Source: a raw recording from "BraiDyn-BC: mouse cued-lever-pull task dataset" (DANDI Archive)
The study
The collection links wide-field calcium imaging of the dorsal cortex to behaviour while mice learn, over 15 sessions, to pull a lever after a tone for water. The same mice were also imaged at rest and, under anaesthesia, during sensory stimulation.

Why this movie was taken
It is one of many routine recordings, an excerpt not chosen for its content. Male mouse VG1-GC#105 (VGluT1-Cre::Ai162, 147 days old), awake, head-fixed and satiated, rests after the day 15 task; no tones or rewards, lever free. GCaMP6s in excitatory neurons reports population activity, not single cells, through intact skull. Olfactory bulbs top, visual cortex bottom, left hemisphere left. Left panel: blue-excited fluorescence, fixed contrast. Right panel: blue minus violet dF/F against each pixel's 25th percentile in this clip, -5.7% (black) to +36.9% (white); some blood-flow signal may remain on vessels. 199 frames, 0-59.4 s, about 0.3 s apart, each averaging 9 raw frames, so faster events are blurred. Spatial scale not recorded. Lever pulls: 1.4-1.7, 17.2, 24.0-24.5, 25.4-25.9, 27.6, 37.8-38.5, 38.9, 39.4-39.7, 56.1-56.8, 57.1-59.1 s; no licks. Load-sensor movement (2 s means, session average 1) is highest at 0-2, 24-28, 38-40 and 56-60 s.

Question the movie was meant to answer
How does activity across the dorsal cortex vary at rest, and does it relate to spontaneous movements and lever pulls?

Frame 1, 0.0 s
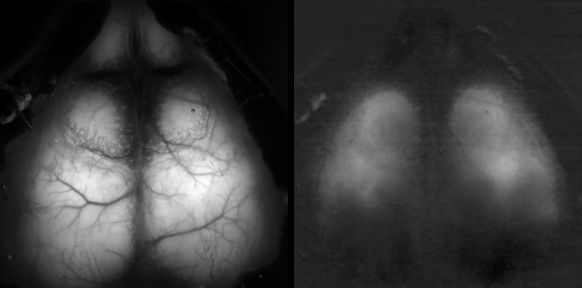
The dorsal cortex of an awake mouse lies under intact skull, with the olfactory bulbs in front, then frontal motor areas, somatosensory cortex to the side and behind, retrosplenial cortex along the midline and visual cortex at the back. Its glutamatergic neurons carry GCaMP6s, which brightens when calcium enters firing cells. Each pixel therefore pools many cell bodies, dendrites and axons, and the slow sensor outlasts the spikes that drive it. Haemoglobin in the surface vessels and midline sinus absorbs light, which is why they look dark in the raw fluorescence.

These areas are linked by thalamic loops, long-range cortical axons and the callosum, and in other mouse work spontaneous movement and arousal strongly shape their activity. The recording asks whether that holds here, with no tone or reward to drive the animal.

The cortex is already active at the start: frontal motor and lateral somatosensory territories sit well above their own baseline in both hemispheres, with the strongest focus in right somatosensory cortex, while midline and visual areas stay near baseline or slightly below. The first lever pull is still 1.4 s away, but body movement is high in this window, so the pattern probably reflects ongoing movement or its sensory feedback; one frame cannot separate these from preparation or arousal.

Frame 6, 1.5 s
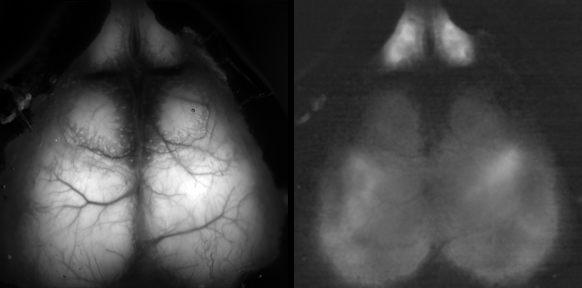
The cortex switches from a frontal-lateral pattern to a posterior one while the olfactory bulbs turn on strongly. Frontal motor and lateral somatosensory cortex stay active until about 0.6 s, then fade. As GCaMP6s itself decays slowly, firing there probably dropped before the signal did. From 0.9 s both bulbs rise together, becoming the brightest tissue by 1.5 s, as visual and retrosplenial areas climb above baseline on both sides. Somatosensory activity reorganises rather than simply ending: an oblique band sharpens on the right, with a weaker counterpart on the left.

In the bulb, the likely source is mitral and tufted cells, glutamatergic neurons whose dendrites fill the surface glomeruli. A sniffing bout would explain their shared rise, and the posterior spread suggests an accompanying change in arousal, but neither breathing nor pupil is shown. The change starts about half a second before the lever pull at 1.4 s, so the pull cannot have triggered it; pull-related calcium may still be building.

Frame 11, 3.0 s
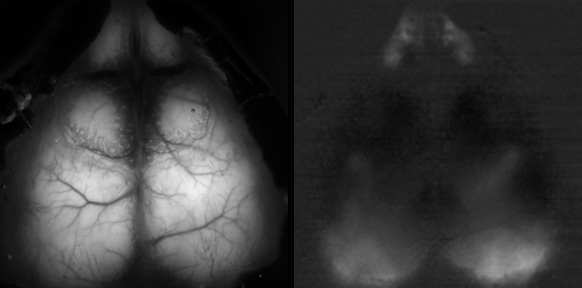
Activity leaves the frontal and somatosensory cortex and settles in visual cortex. The somatosensory bands peak on both sides at 1.8 s, stronger on the right, just after the lever pull ends. Limb and body feedback may have added to them, although the bands began forming before the pull. They then fade over about a second, a decline that includes the sensor's own decay.

Anterolateral frontal cortex falls below baseline by 2.1 s, and frontal motor cortex is low by 3.0 s, quieter than for at least three-quarters of this clip. Reduced drive as movement ends is plausible, but imperfectly subtracted blood-flow change could deepen the dip.

Visual cortex is not just decaying more slowly: it brightens anew at 2.7 s, and on the right activity extends from the posterolateral edge toward the midline and is still rising at 3.0 s as the left fades. Its source could be arousal or spontaneous visual drive. The bulbs rebound slightly at the same 2.7 s, hinting at a brief shared drive, but then halve while right visual cortex keeps rising, so one drive cannot explain both throughout.

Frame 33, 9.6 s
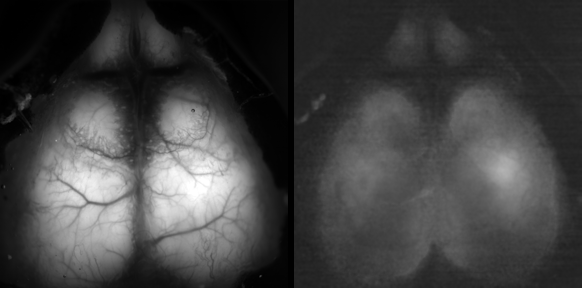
With the lever still, the cortex moves its activity forward and then recruits most of its dorsal surface. By 4.2 s visual cortex has largely gone quiet, except for a right posterolateral remnant, while frontal motor areas rise on both sides and parts of the bulbs dip below baseline. Lateral somatosensory areas follow, left more clearly at 4.8-5.1 s and both by 6.3 s, before posterior cortex falls low again at 7.5 s.

A second recruitment then begins: by 8.4 s frontal cortex, retrosplenial cortex and a right somatosensory band are active together, and by 9.6 s nearly all areas are raised, most strongly right somatosensory cortex, at about 22%. Such breadth suggests a shared arousal or thalamic drive. The load sensor is also raised between 8 and 10 s (0.9, against 0.2 in the preceding four seconds), so a modest body movement without a pull could supply the focus; a vessel-edged streak near the midline warns of residual blood-flow signal.

The frontal activation at 4-6 s, with the load sensor at 0.2, needs neither a lever pull nor strong movement, though smaller movements remain possible.

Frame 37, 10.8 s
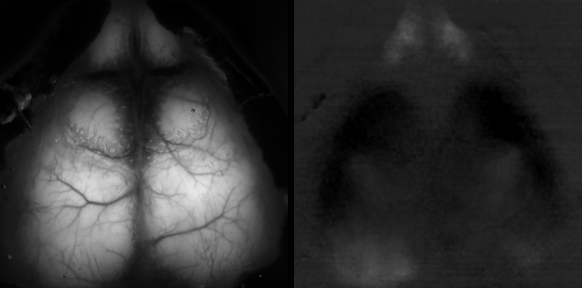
The widespread activation ends from front to back while the olfactory bulbs surge, and cortex goes from broadly raised to mostly suppressed in about a second. At 9.9 s both bulbs brighten abruptly, visual cortex rises on both sides, and the left somatosensory band sharpens to join the right, as frontal cortex already fades. By 10.2 s anterolateral frontal cortex is below baseline; the somatosensory bands fade next, and by 10.8 s only a left-biased visual remnant and the weakening bulbs stay raised.

This order resembles the one around the first lever pull, but no pull occurs here. Body movement was modestly raised at 8-10 s and fell back to 0.2 at 10-12 s, so the sequence is probably a small-movement or arousal change, perhaps with sniffing, rather than a lever response.

The frontal fall looks fast for slow GCaMP6s decay alone. Firing probably stopped: the blue-excited signal before blood correction also drops below its own baseline here, so the dip does not come from the correction, although blood-volume change could still alter its depth.

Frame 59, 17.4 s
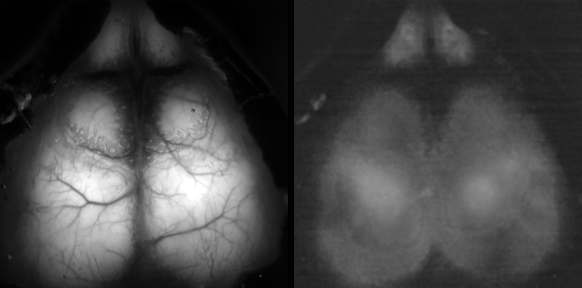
The cortex alternates between frontal, broad and quiet states, then almost all of it activates with the olfactory bulbs around the second lever pull. By 12.0 s frontal motor cortex and a strong right lateral somatosensory focus are active while posterior areas are low. At 12.3-12.6 s most of the cortex and the bulbs rise together; the bulbs fade more slowly, so at 12.9 s they remain raised over a mostly quiet cortex. By 13.5 s nearly the whole dorsal surface is about 4% below baseline. Frontal activity returns by 14.1 s and narrows to both anterolateral frontal areas at 15.3 s, with posterior cortex and bulbs below baseline. Body movement stays low here (0.2-0.5), so these repeats without pulls support an internally driven or small-movement rhythm.

After weak, patchy activity at 16.2 s, the dorsal surface is broadly raised at 17.4 s, peaking bilaterally in medial somatosensory-parietal cortex, more extensively on the left. The foci probably lie in limb or trunk territory, so feedback from the pull at 17.2 s could contribute, with arousal raising the rest. Frontal cortex is already up at 17.1 s, but the rise's start relative to the pull is unresolved, and a midline streak suggests some blood-flow contamination.

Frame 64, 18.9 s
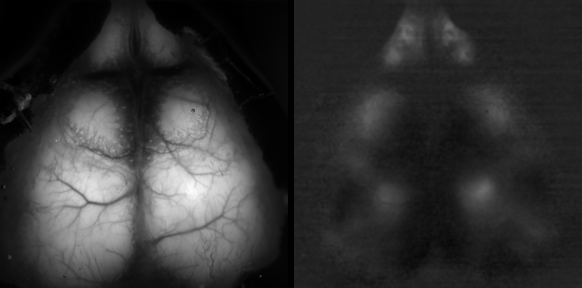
After the second pull, the cortex narrows from broad activation to paired foci in medial somatosensory-parietal cortex and anterolateral frontal cortex, while the olfactory bulbs stay active. Frontal cortex loses most of its signal within one frame, by 17.7 s, faster than GCaMP6s decay readily allows. Some of the breadth at 17.4 s may therefore have been motion or blood-flow signal rather than shared recruitment.

The somatosensory-parietal foci outlast it. Oblique bands extending laterally from them strengthen again at 18.3 s, when visual cortex also brightens briefly on both sides. By 18.9 s the bands have faded, midline and much of posterior cortex lie below baseline, and the right focus outlasts the left. Lingering limb or trunk feedback, or continued small movements, could sustain these foci beyond the pull; slow sensor decay also contributes.

Anterolateral frontal cortex flickers on at 18.0 s, weakens, then holds at 18.6-18.9 s. This is renewed drive, not residual calcium, and probably reflects orofacial or other motor activity, though no licks are recorded.

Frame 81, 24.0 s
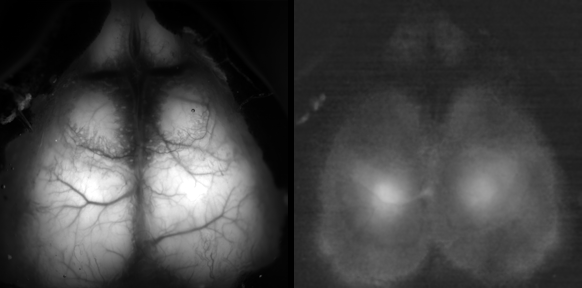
The cortex falls quiet, rebuilds from the front, then strongly activates paired medial somatosensory-parietal areas as the third lever pull begins. At 19.8 s the bulbs and retrosplenial-visual cortex are below baseline and only those paired foci persist weakly. Frontal and lateral somatosensory areas rise together by 20.7 s, visual cortex joins by 21.3 s, and frontal activity then narrows to medial motor strips. Lateral somatosensory areas rise again on both sides at 22.2-22.8 s, before the pull.

The left medial focus doubles to about 15% at 23.7 s, before the pull, and at 24.0 s both foci surge, the left more intensely, over a broadly raised cortex and weakly active bulbs. The left focus also brightens in the raw fluorescence, although a vessel-following streak suggests some added blood-flow signal. The same sites peaked around the 17.2 s pull, so they probably process limb or trunk movement. Because the surge begins before pull onset, pull feedback alone is unlikely; posture or preparation could contribute. In other mice, limb somatosensory cortex was the area most informative about upcoming self-initiated pulls (PMC9671502).

Both foci stay at about 7-11% from 20.1 to 23.1 s, with the load sensor at only 0.2, so lingering feedback from the second pull is a less sufficient explanation.

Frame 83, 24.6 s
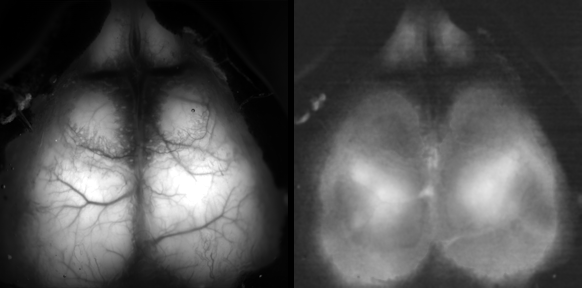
During the third pull, excitatory activity spreads from the paired medial foci along somatosensory cortex, while most of the dorsal surface and the olfactory bulbs are recruited. Within 0.3 s both foci widen into oblique bands running forward and outward, and through 24.6 s the bands' anterolateral ends keep rising, to about 26% left and 29% right, while the medial cores hold near 31%. The right focus, weaker at pull onset, catches up. In known mouse maps this direction runs roughly from hindlimb and trunk toward forelimb and face, so feedback from a wider body movement is likely. The bilateral pattern suggests more than one limb or a shared drive. A territory lateral to each band, perhaps whisker cortex, rises less, so the recruitment is not uniform.

The bulbs keep brightening to 24.6 s, consistent with sniffing. The midline sinus and draining veins flare at 24.3 s and then weaken, so blood-flow or motion signal probably inflates the broad rise; the bands persist as that flare fades, favouring a neural origin.

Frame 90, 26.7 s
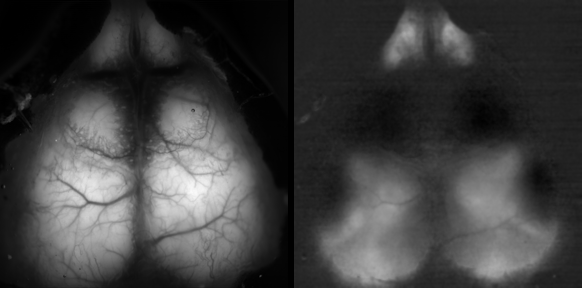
During continued body movement and a fourth lever pull (25.4-25.9 s), the cortex splits into an active posterior-medial half and a suppressed front. Anterolateral frontal cortex is already falling by 25.2 s, before the pull, and lies below baseline by 25.8 s; medial motor strips hold out longer, then fade by 26.7 s. A lateral somatosensory territory, probably whisker cortex, also drops below baseline, while medial somatosensory cortex stays strong through the pull, especially on the right, before easing. Visual cortex stays raised, with a narrow bilateral band along its anterolateral border. The bulbs peak around 25.2-25.8 s, then slowly dim.

Sustained limb and trunk feedback could hold the medial foci, while arousal or sniffing supports the rest. A pull thus coincides with low frontal population activity, so my earlier idea that frontal dips reflect movement ending is weakened. Blood does arrive, but over the active areas: the violet-excited signal implied by the two panels falls about 10-13% across somatosensory and visual cortex, roughly 2 s after the calcium rise, as draining vessels darken. Over frontal cortex it rises slightly while the uncorrected calcium signal falls, so reduced firing, not blood inflow, best explains that dip.

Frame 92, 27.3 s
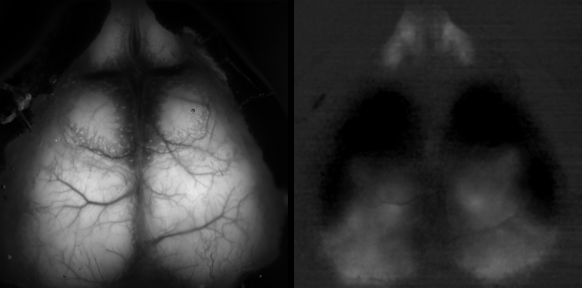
The cortex is losing excitatory activity almost everywhere. Suppression deepens from anterolateral frontal cortex and, by 27.3 s, joins the lateral somatosensory dips into a continuous low belt around both hemispheres. The frontal areas reach the bottom of the display range, so the true depth of the dip is hidden. Medial motor cortex, which held out longest, is now included.

Somatosensory and visual cortex fade in parallel, as expected if drive has dropped and GCaMP6s is decaying. Small medial somatosensory-parietal foci stand out from the falling surround, the right more clearly, so limb or trunk input probably lingers there. The bulbs, already dimming since about 26.4 s, lose roughly half their signal between 26.7 and 27.3 s, suggesting that a sniffing bout may be ending.

The next pull comes at 27.6 s, so this frame shows no frontal build-up 0.3 s before it. Sparse preparatory firing could be lost in the population average. The frontal dip is also present in the uncorrected calcium signal (about -4%), and the slight violet-channel rise there adds to it, so lower firing is likely but its size is uncertain. Blood inflow, still strong over somatosensory cortex, does not account for it.

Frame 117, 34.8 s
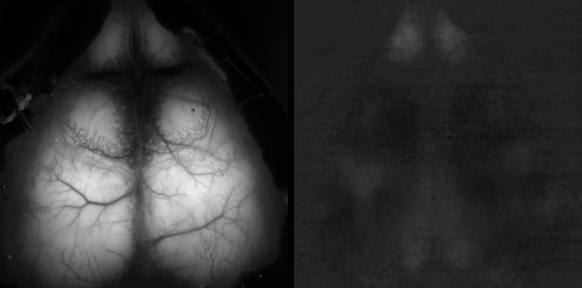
As the movement bout ends, the cortex leaves its limb-and-trunk pattern and returns to alternating frontal-lateral and posterior states with the lever still. By 28.5 s, after the brief pull at 27.6 s, frontal cortex has climbed back near baseline and the medial somatosensory-parietal foci are only faint. They are gone by 29.7 s, when oblique strips resembling the earlier active bands sit below baseline. This timing fits input from body movement that has now stopped; the undershoot is mostly an upswing of the violet correction signal as blood leaves, so it says little about firing.

By 30.3 s frontal motor cortex and the lateral, probably whisker, territories are active on both sides, and at 31.2 s the activity is strongest laterally, where it was suppressed during the bout. Whisking could explain this but is not shown. Activity is near baseline at 32.4 s; by 33.6 s frontal and somatosensory areas are low while visual cortex is raised.

At 33.9 s both anterolateral frontal areas jump within one frame from about -1% to 13%, with lateral cortex following, then fade by 34.8 s. A brief synchronous burst of frontal firing is the likely source, since no pull occurs and the load sensor reads 0.1. The bulbs then rise weakly over a nearly quiet cortex at 34.8 s, suggesting partly independent olfactory drive.

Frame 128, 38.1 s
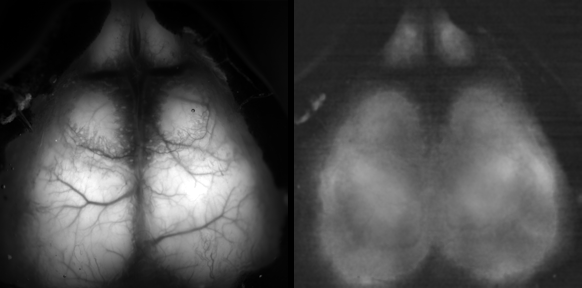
The cortex builds activity from the front for about two seconds, then recruits nearly its whole dorsal surface during the sixth lever pull (37.8-38.5 s). At 35.4 s both anterolateral frontal areas switch on while oblique somatosensory strips fall below baseline; those strips recover as frontal activity widens. By 36.9 s frontal motor and lateral, probably whisker, cortex are active on both sides, with posterior cortex and bulbs low. This could include preparation, but the same pattern appeared at 31.2 s with no pull near, so it does not by itself predict one.

Between 37.5 and 38.1 s the somatosensory bands surge bilaterally and the bulbs swing from below baseline to bright. The bands' return with another pull supports limb-and-trunk input, while the abrupt bulb rise suggests sniffing or arousal. Unlike in the earlier bout, the lateral edge is as strong as the bands and on the right is the most active site, so whisker or face movement may be added.

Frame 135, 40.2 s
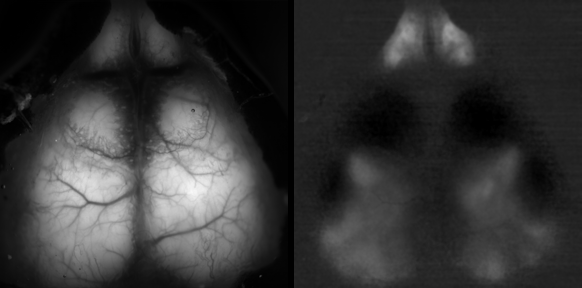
The cortex repeats the split seen during the earlier movement bout: somatosensory and posterior areas stay active through two further pulls while frontal and lateral areas are suppressed. Somatosensory bands sharpen by 38.4 s and peak around 38.7 s, strongest at their anterolateral ends, probably forelimb territory, as paired spots brighten along the anterolateral border of visual cortex. Frontal cortex is already fading then; its anterolateral part reaches baseline at 39.0 s and lies below it by 39.3 s, with medial motor cortex following later. Lateral, probably whisker, cortex drops too, so its stronger recruitment was only a feature of bout onset, not of the whole bout.

The bands hold at reduced strength around the 39.4-39.7 s pull, and the medial foci edge up by a few percent at 39.9 s, consistent with some limb feedback, before the bulbs and all active cortex dim together at 40.2 s. Until then the bulbs stay bright, as sustained sniffing would predict. The repetition makes a frontal drop after movement onset more credible. As before, the signature of blood inflow lies over somatosensory and visual cortex rather than the front, so inflow probably does not create the frontal dip.

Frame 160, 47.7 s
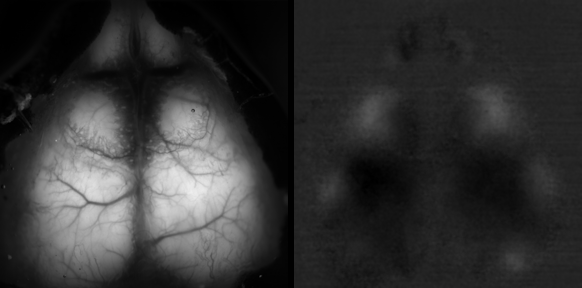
With the lever still, the cortex leaves its movement-bout pattern and resumes alternation between frontal-lateral and posterior-bulb states. By 41.4 s frontal cortex has recovered to near baseline, while the lateral, probably whisker, dips persist and the bulbs briefly rebound. Anterolateral frontal cortex then activates, more strongly on the left, and at 43.2 s bursts to about 17% on both sides with lateral cortex joining. The burst halves in about 0.4 s, close to the 0.4-0.5 s half-decay of GCaMP6s in other transgenic mice (PMC4177405), so the firing was probably brief.

Activity then moves back: the somatosensory bands reach about 10% at 44.4 s, stronger on the right, and by 45.3 s a faint version of the bout pattern remains over a low anterolateral front. The bulbs surge to nearly 20% at 46.2 s, with visual cortex and its anterolateral border raised. Body movement is modest at 44-46 s (0.6) and clearly raised at 46-48 s (1.7) without any pull, so movement or sniffing, rather than the lever, may drive this sequence.

At 47.4-47.7 s the front is active again, the bulbs are low and the somatosensory strips sit about 4% below baseline. Raised body movement in this window thus does not always recruit somatosensory cortex. The strips' dip comes mainly from the violet correction signal, so suppressed firing there is uncertain.

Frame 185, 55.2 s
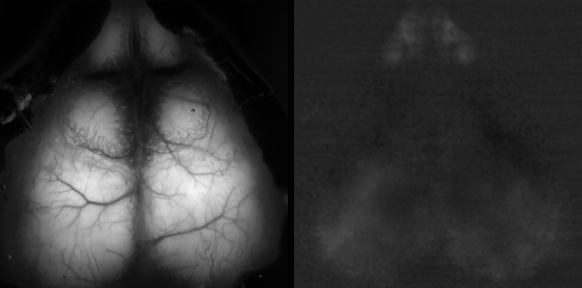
With the lever still, the cortex holds a frontal-lateral state for about two seconds and then swings rapidly between frontal bursts and posterior activity. Frontal motor and lateral, probably whisker, areas strengthen together by 48.9 s and stay high at 50.1 s as visual cortex falls low. Activity turns broad and fades by 51.6 s, with the bulbs peaking at 51.0 s. Anterolateral frontal cortex then fires two short bursts, to about 10% at 51.9 s and 12% at 53.1 s, each gone within roughly 0.6 s. Between and after them the front is suppressed to -5% or lower, in a belt continuing into lateral cortex, at 52.5-52.8 and 54.0-54.3 s. Visual and retrosplenial cortex rise as the second dip forms, and a weaker broad rise at 54.9 s ends the sequence.

That belt resembles the one in the movement bouts but forms over 10 s after the last pull, and it is present in the calcium signal before blood correction, so neither a pull nor delayed inflow is required; firing probably drops. The medial somatosensory bands stay largely quiet, consistent with their carrying a limb-and-trunk component added during bouts. An arousal or whisking cycle could drive the rest.

The bulbs tend to be low during the frontal bursts and raised as the front falls, so their drive is not simply shared with frontal cortex. At 55.2 s, 0.9 s before the next pull, no frontal build-up is visible.

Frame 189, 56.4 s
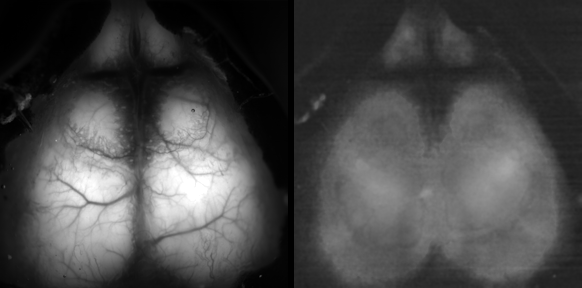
The cortex ignites from front to back as the mouse begins the ninth pull (56.1-56.8 s). Anterolateral frontal cortex switches on bilaterally by 55.5 s, then frontal motor and lateral, probably whisker, areas join by 55.8 s while the oblique somatosensory strips stay suppressed. At pull onset most of the dorsal surface rises with the front still leading; by 56.4 s somatosensory bands surge on both sides, strongest anterolaterally on the right, probably in forelimb territory.

This resembles the build-up before the sixth pull, compressed into under a second. Frontal activity could contribute to preparation, although similar activation has occurred without pulls. Because the bands surge mainly after pull onset here, while at 24.0 s they were already strong, movement feedback fits better this time. This mouse was trained to pull with its right forelimb, whose cortical territory lies mainly on the left, so the right-sided bias points to other limbs or the body as well.

The bulbs dip below baseline during the frontal rise and brighten only by 56.4 s, so any sniffing or arousal drive reaches them later. The midline vessel flare suggests that blood-flow or motion signal inflates the widespread rise.

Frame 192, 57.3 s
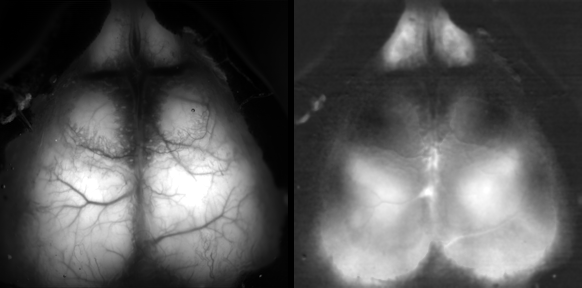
The cortex moves toward its movement-bout split a third time: anterolateral frontal activity falls back to baseline and lateral, probably whisker, cortex lags, while somatosensory, visual and olfactory activity grows. Anterolateral frontal cortex has dropped from about 14% at 56.1 s to 5% at 56.7 s, during the ninth pull, and is near baseline at 57.0-57.3 s, without a clear undershoot; lateral cortex stays several percent above baseline. Medial motor cortex again holds out longer. The tenth pull (57.1-59.1 s) therefore starts as frontal activity is falling to its baseline, so high frontal population activity at that moment is not needed to launch it. The fall also appears in the uncorrected calcium signal, so reduced firing or inhibition fits better than a blood-flow effect.

On the right, somatosensory activity is strongest anterolaterally at 56.7 s, then peaks medially by 57.3 s, the reverse of the spread at 24 s. Forelimb input probably came first, with hindlimb or trunk joining as the movement widened, so this recruitment order is not fixed; the trained pulling limb is the right one, so the right hemisphere probably reports other body parts as well. The bulbs jump by 56.7 s and stay high, consistent with sniffing. The midline sinus flare at 57.3 s suggests that blood-flow or motion signal inflates the later rise.

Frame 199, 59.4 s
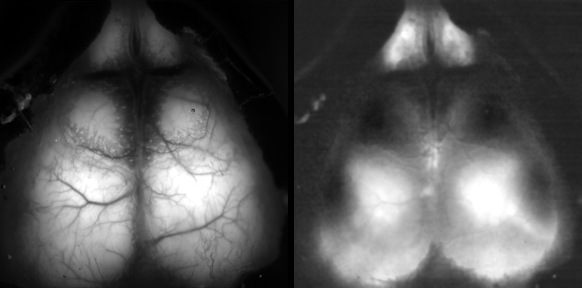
The cortex holds its movement-bout split for more than two seconds, through the tenth pull and the strongest body movement of the clip, so the split can be a sustained state as well as a brief transition. The medial somatosensory-parietal foci stay near their maximum; the right one spreads until it saturates the display by 58.8 s, hiding its true peak, while the left plateaus near 35% and its anterolateral end falls from about 24% to 16%. On the right, a narrow band runs from the focus along the anterolateral border of visual cortex. Such maintained signal requires continuing excitatory drive, probably limb and trunk feedback, but the late widening is less secure: uncorrected fluorescence is flat or falling at the unsaturated sites while the violet signal drops as blood arrives. The lever was trained for the right forelimb, whose territory is mainly in the left hemisphere, so the stronger right side points to other limbs or the trunk.

Anterolateral frontal cortex dips to about -4% on the left and -3% on the right at 58.2-58.5 s, then eases; lateral cortex dips only slightly below baseline on the left and stays above it on the right. Uncorrected frontal fluorescence is not below baseline here, so this undershoot comes from the correction and need not mean suppressed firing. The bulbs stay high, as sustained sniffing would predict.

At 59.4 s, 0.3 s after release, the pattern persists, consistent with ongoing movement and slow GCaMP6s decay. Across the clip, bulb, somatosensory and posterior activity rises with body movement, while frontal-lateral activity alternates with or without it.

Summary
Glutamatergic neurons across the dorsal cortex, linked by thalamic and callosal loops, move through shared, largely bilateral states at rest. GCaMP6s reports these as slow population averages. Early on, with the mouse moving, frontal and lateral somatosensory activity (0 s) gives way to bulb and posterior activity by 1.5 s. With the lever still, frontal-lateral and posterior states alternate (about 3-16, 29-36 and 41-55 s), with occasional broad recruitment (9.6 s) and brief bilateral frontal bursts of 12-17% (33.9, 43.2, 53.1 s). A brief pull at 17.2 s accompanies broad activity with paired medial somatosensory-parietal foci.

In three movement bouts with pulls (about 24-28, 38-40 and 56-59 s), most of the cortex rises, then splits: somatosensory bands, visual cortex and bulbs stay active while anterolateral frontal and lateral, probably whisker, cortex falls. In the first two bouts the fall goes below baseline (26.7, 39.9 s); in the third it reaches about baseline, with a small frontal undershoot at 58.2 s that depends on the blood-flow correction. The foci probably carry limb and trunk signals; arousal or sniffing may drive the rest. The bands disappear as the first two bouts end, and the alternation resumes; the third bout is still active when the clip stops.

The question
Partly answered. Resting activity varies strongly and in organised patterns, many without pulls (9.6, 15.3, 43.2, 52.8 s). Compared with the load sensor in 2 s bins, the bulbs follow body movement most closely (rank correlation 0.85), then medial somatosensory cortex (0.69) and visual cortex (0.55). Anterolateral frontal (-0.15) and lateral (0.11) cortex do not, because they rise at bout onset and fall later, and fluctuate about as much when the mouse is still. Two other recordings in this dataset, another mouse at rest and this mouse in an earlier task session, show a similar map: bulbs, somatosensory and posterior cortex higher with movement, frontal cortex not. The link is not strict: the medial foci persist at 20-23 s with almost no movement, and movement at 46-48 s, without a pull, barely recruits them.

Pulls themselves have no unique signature: frontal activation precedes some (36.9, 55.5 s) but also occurs alone (31.2 s), the medial foci begin to rise before the 24.0 s pull, and the tenth pull begins as the front falls to baseline. Pulls cluster within body movement, so the two cannot be cleanly separated. Blood arrives over active somatosensory and visual cortex about 2 s after the calcium rise, so the correction shapes late amplitudes there and the depth of frontal dips. One minute, one mouse and 0.3 s sampling also limit causal claims.

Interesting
1. Anterolateral frontal and lateral cortex often rise and fall together (correlation 0.66), in brief bilateral bursts as well as slower states. They may form an orofacial-whisker network with its own rhythm. They are not simply opposed to the medial somatosensory bands: the two rise together at bout onset and separate later. Epileptiform events known from some GCaMP6 mice, largest in anterolateral cortex and usually symmetric (PMC5604087), are an untested alternative for the bursts. Test with face and limb video, sensory maps, faster sampling with field-potential recording, and a calcium-insensitive fluorophore control for blood flow.

2. The bulbs track body movement better than any cortical area measured, yet rise weakly over nearly quiet cortex at 34.8 s and tend to be low during frontal bursts. Sniffing that accompanies movement, only loosely coupled to frontal state, could explain this; moderately likely. Test with nasal airflow recording and brief naris occlusion.

3. A narrow band follows the anterolateral border of visual cortex during bouts (26.7, 59.4 s; paired spots at 38.7 s) and follows movement (0.84) better than visual cortex itself. It could be a higher visual or parietal area combining body and visual signals. A similar bilateral movement-linked zone in another mouse, with different vessels, makes a vessel artefact less likely; moderate confidence. Test with retinotopic mapping and movement in darkness.

